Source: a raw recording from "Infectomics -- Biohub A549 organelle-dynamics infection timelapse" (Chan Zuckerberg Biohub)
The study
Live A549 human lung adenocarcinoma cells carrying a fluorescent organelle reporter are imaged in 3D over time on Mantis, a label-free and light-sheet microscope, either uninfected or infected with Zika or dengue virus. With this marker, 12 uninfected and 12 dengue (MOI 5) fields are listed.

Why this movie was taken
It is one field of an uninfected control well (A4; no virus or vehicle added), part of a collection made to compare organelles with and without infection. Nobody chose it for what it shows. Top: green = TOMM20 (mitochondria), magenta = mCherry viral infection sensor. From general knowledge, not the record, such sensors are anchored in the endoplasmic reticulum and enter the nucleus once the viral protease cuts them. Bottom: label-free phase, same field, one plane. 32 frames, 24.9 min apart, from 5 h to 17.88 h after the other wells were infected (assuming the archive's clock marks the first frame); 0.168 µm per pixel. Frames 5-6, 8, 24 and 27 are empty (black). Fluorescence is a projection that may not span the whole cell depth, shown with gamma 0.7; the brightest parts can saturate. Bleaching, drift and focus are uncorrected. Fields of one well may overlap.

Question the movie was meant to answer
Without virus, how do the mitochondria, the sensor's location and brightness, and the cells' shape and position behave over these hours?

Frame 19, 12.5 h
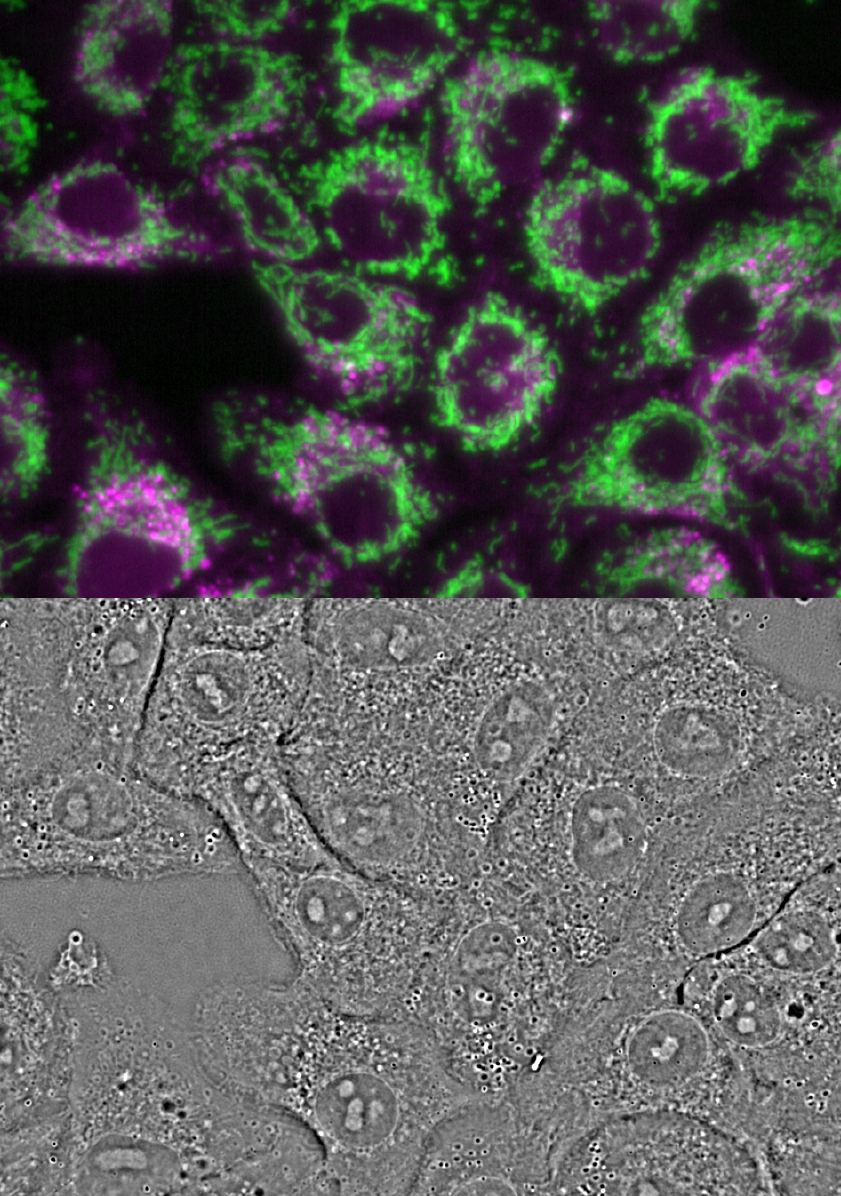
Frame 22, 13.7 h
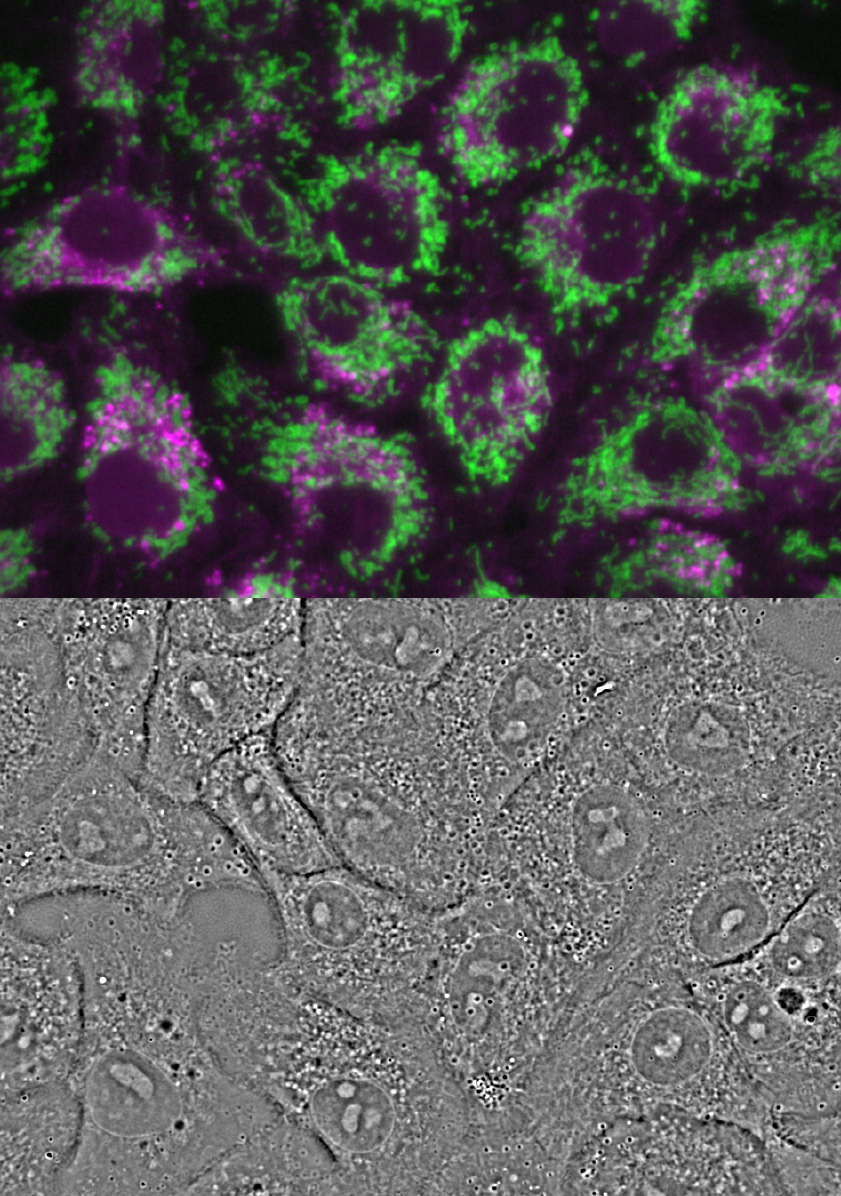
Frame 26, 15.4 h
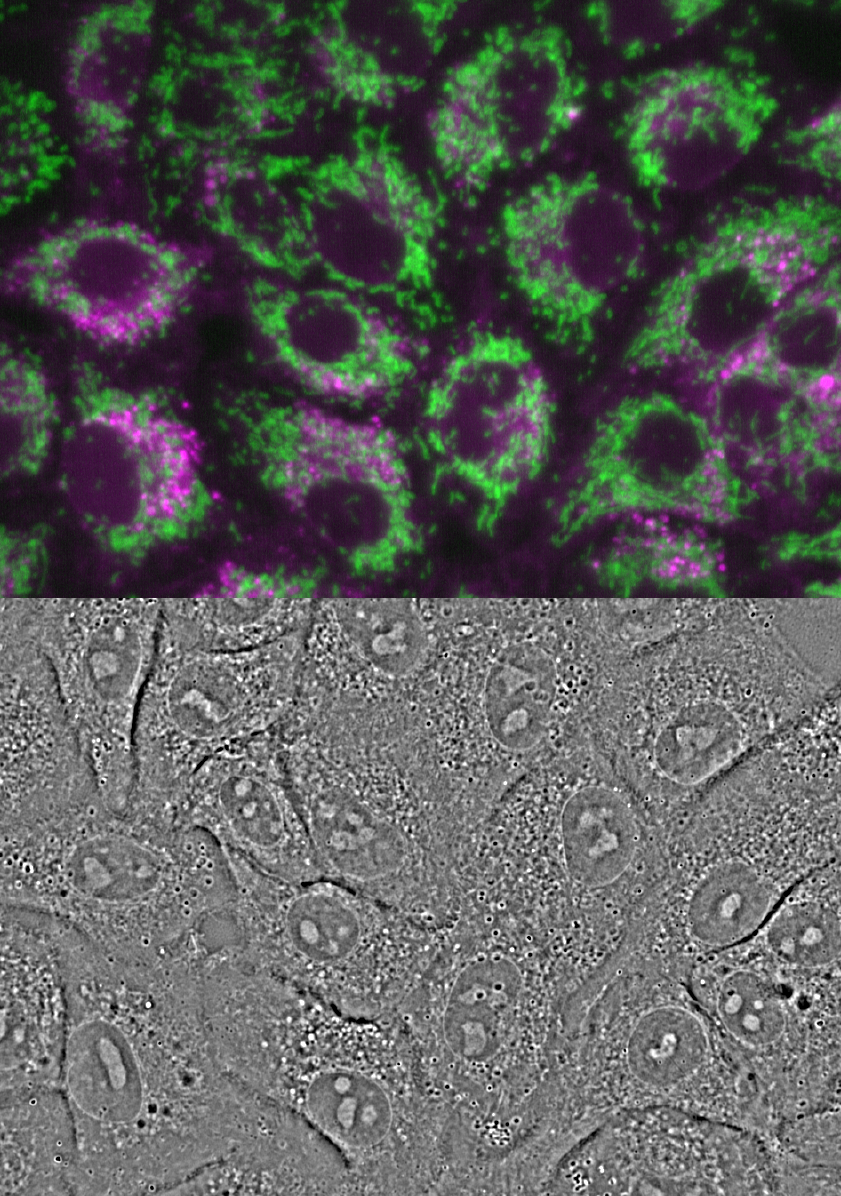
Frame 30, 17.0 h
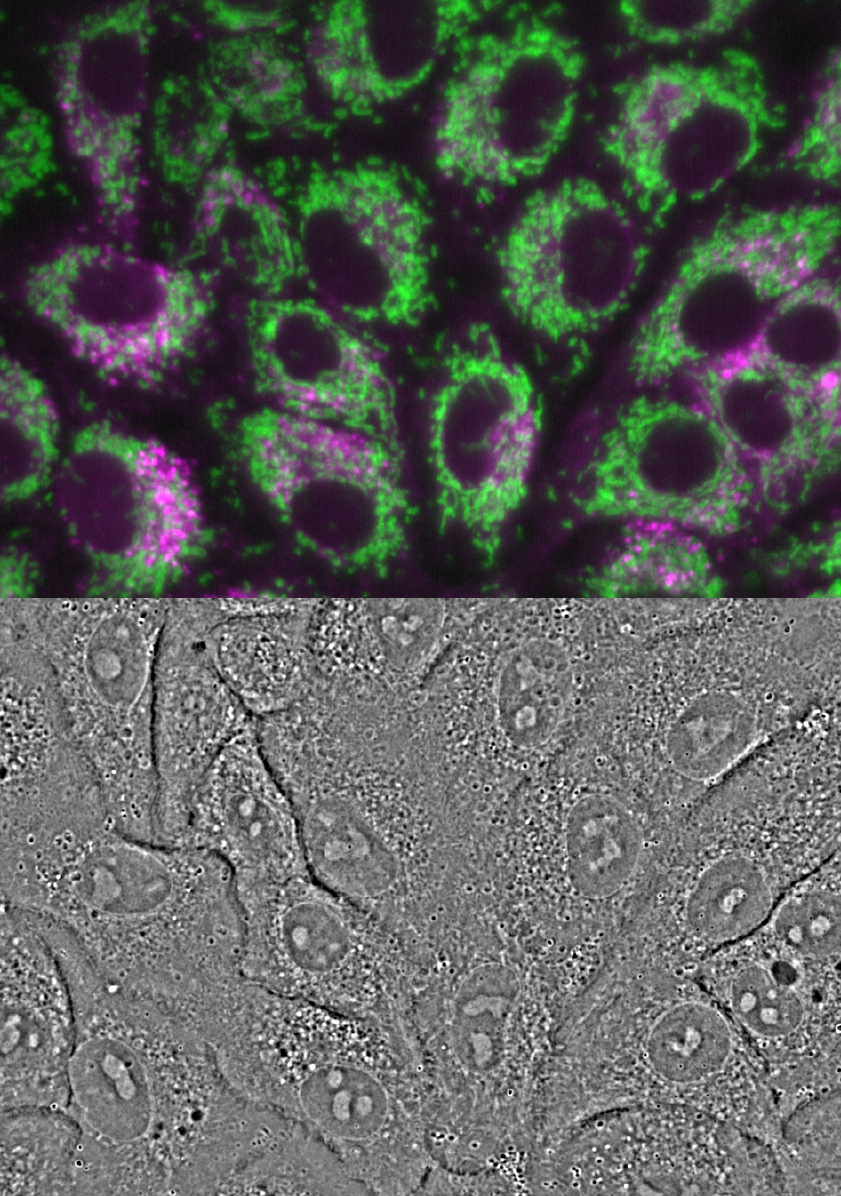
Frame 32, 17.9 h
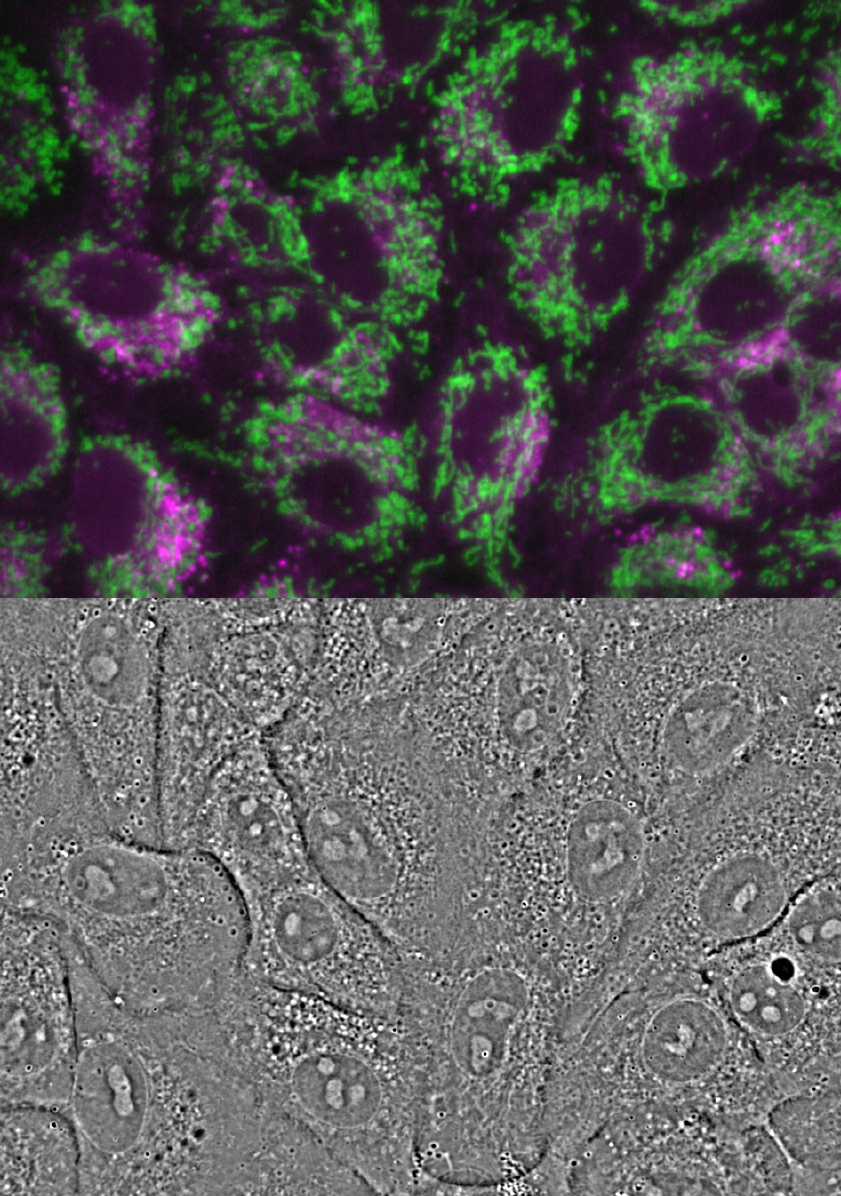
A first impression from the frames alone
Nucleus of the migrating cell appears to rotate together with its organelle cap. This nucleus carries one rod-like nucleolus that works as a natural angle marker. It lies roughly along the shore at 12.5 h, is oblique by 13.7-15.0 h and is steeper by 15.4-17.0 h. The sensor puncta move in the same rotational sense, from ahead of the nucleus to its side. This suggests that nucleus and perinuclear organelles turn as a unit, rather than puncta sliding around a fixed nucleus. Nuclear rotation driven by dynein and microtubules or by actin is known in other migrating cells. The link to contact or gap closure is a guess, and nucleolar reshaping or tilt in one phase plane could mimic rotation.

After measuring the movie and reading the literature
Nucleus turns; organelle cap follows out of step
In one uninfected lung cancer cell closing a gap, the nucleus turned by about 70 degrees and the cluster of sensor spots beside it swung the same way but mostly later, partly because the nucleus slid past it, so the two probably did not turn as one rigid unit.

A cell in the lower left of this uninfected field crawls into a bay and stops among its neighbours. Its nucleus holds one rod-shaped nucleolus. The first reader proposed that the nucleus and its organelle cap turn as a unit.

What could not be tested comes first. There is no 3D phase stack or chromatin label to exclude tilt, no second cell in which I measured the timing, and no perturbation. Mechanism is therefore open.

The net turn is real. The rod lies flat at 12.5 h (-1 deg), reaches 68 deg by 15.4 h and then stays between 60 and 76 deg. It keeps its size, and the nuclear outline turns too. Registration of the nuclear interior gives +70 deg, though that includes the rod. With the rod masked, nucleoplasm texture supports turning over frames 20 to 25 as a whole, but it barely separates turning from not turning within frames 20-23, and the direction of the off-centre nucleolus changes only 7 deg there. So early turning of the whole nucleus is likely rather than proven. Other nuclei in the field turn either way, which excludes drift.

The "unit" reading holds only in direction. The sensor cap swings about 100 deg, mostly late: in frames 19-23 the rod turns 41 deg and the cap 3; in frames 26-32, 8 and 43. Other sensor measures give a smaller early lag, +5 to +12 deg against +31 over frames 20-23. Mitochondria at middle radius moved +41 to +46 deg in that interval, keeping pace with the nucleus, which is against a general lag. Much of the cap's swing in frames 23-26 is geometry, because the nucleus slides up and left past it. Granules at the rim and farther out hint at a nuclear surface layer turning ahead of the outer cytoplasm, but their identity is uncertain and later frames do not fit neatly.

Projection, a single phase plane, two empty frames within the swing and the field edge at the start could all distort the timing. They are unlikely to create the net 70-degree turn.

Turning is not peculiar to this cell: 4 of 39 nuclei tracked to the end, in 3 of 5 other movies, turned at least 60 deg; three were checked by eye. Nuclear rotation in migrating cells is established (PMC5974301; PMC6527386). Left as new is one cell's possible delay between nucleus and sensor cap, a weak lead. Searches covered titles and abstracts only.

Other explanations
Rod reshaping, tilt, or rod turning inside the nucleus: against it, near-constant rod size, outline axis, and texture over 20->25; for it, the weak rod-free evidence in f20-23. About 7% for the whole event, about 20% for the early part.
Rigid nucleus-plus-cap rotation (first reader): same sense, total 77 against 102 deg, and mitochondria at mid radius keep pace; against it, the sensor timing in most measures. About 25%.
Whole-cell turning or repolarisation: left boundary stays near-vertical while the nucleus turns, which speaks against rigid cell turning; repolarisation driving the later cap shift is possible and untested.
Puncta sliding round a fixed nucleus: not supported, the nucleus turns.
Drift or field rotation: excluded, nuclei in the same field turn either way or little.
Infection: not needed; uninfected well.
Projection or excerpting: fluorescence is a projection that may miss depth, so a cap moving over or under the nucleus could appear to lag; mitochondrial brightness and focus vary between frames; phase is one plane, so tilt is not excluded; frames 24 and 27 are missing exactly within the swing; the image edge cuts the nucleus and cap region at f19-20.

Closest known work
Nearest opened: PMC5974301 (passages). It states that dynein and microtubules drive rotation of the interphase nucleus, that the actin cap and intermediate filaments oppose it, and that fibroblast nuclei re-orient in xy with the future migration axis; it cites Gerashchenko 2009, Levy & Holzbaur 2008, Wu 2011 and Maninova & Vomastek 2016 (not opened). Same: in-plane nuclear turning in migrating cells. Different: other cell types; no timing against an organelle cap in the passages read. Alignment with a migration axis was not measured here.
PMC6527386 (opened at passages): review; persistent migrants translocate an elongated nucleus, slow cells rotate a round one. Same: turning in a slowing cell. Different: no organelle timing in the passages read.
PMC9120458 (abstract only): ER remodelling affects nuclear positioning in a wound assay; no rotation in the abstract.
PMC3972233 (abstract only): nuclear motility in patterned glioma cells.
Left as new: only the one-cell timing difference between nucleus and sensor cap.

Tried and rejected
Raw threshold of the nucleolus fragmented at f18 and f21-22; replaced by an oriented-window fit. Texture registration over long gaps mostly too noisy. Phase granularity angle (-75, -71, -71, -80, -85 at f20-25, then +19 by f32) also lags, but has low angular concentration and is contaminated by neighbours. Mitochondrial angle is noisy and in the inner bin unusable, yet part of it goes against the lag and is reported. Of 60 seeded nuclei, 21 tracks ended early and were not used for counts; within-window excursions with large single steps were not counted as turns.

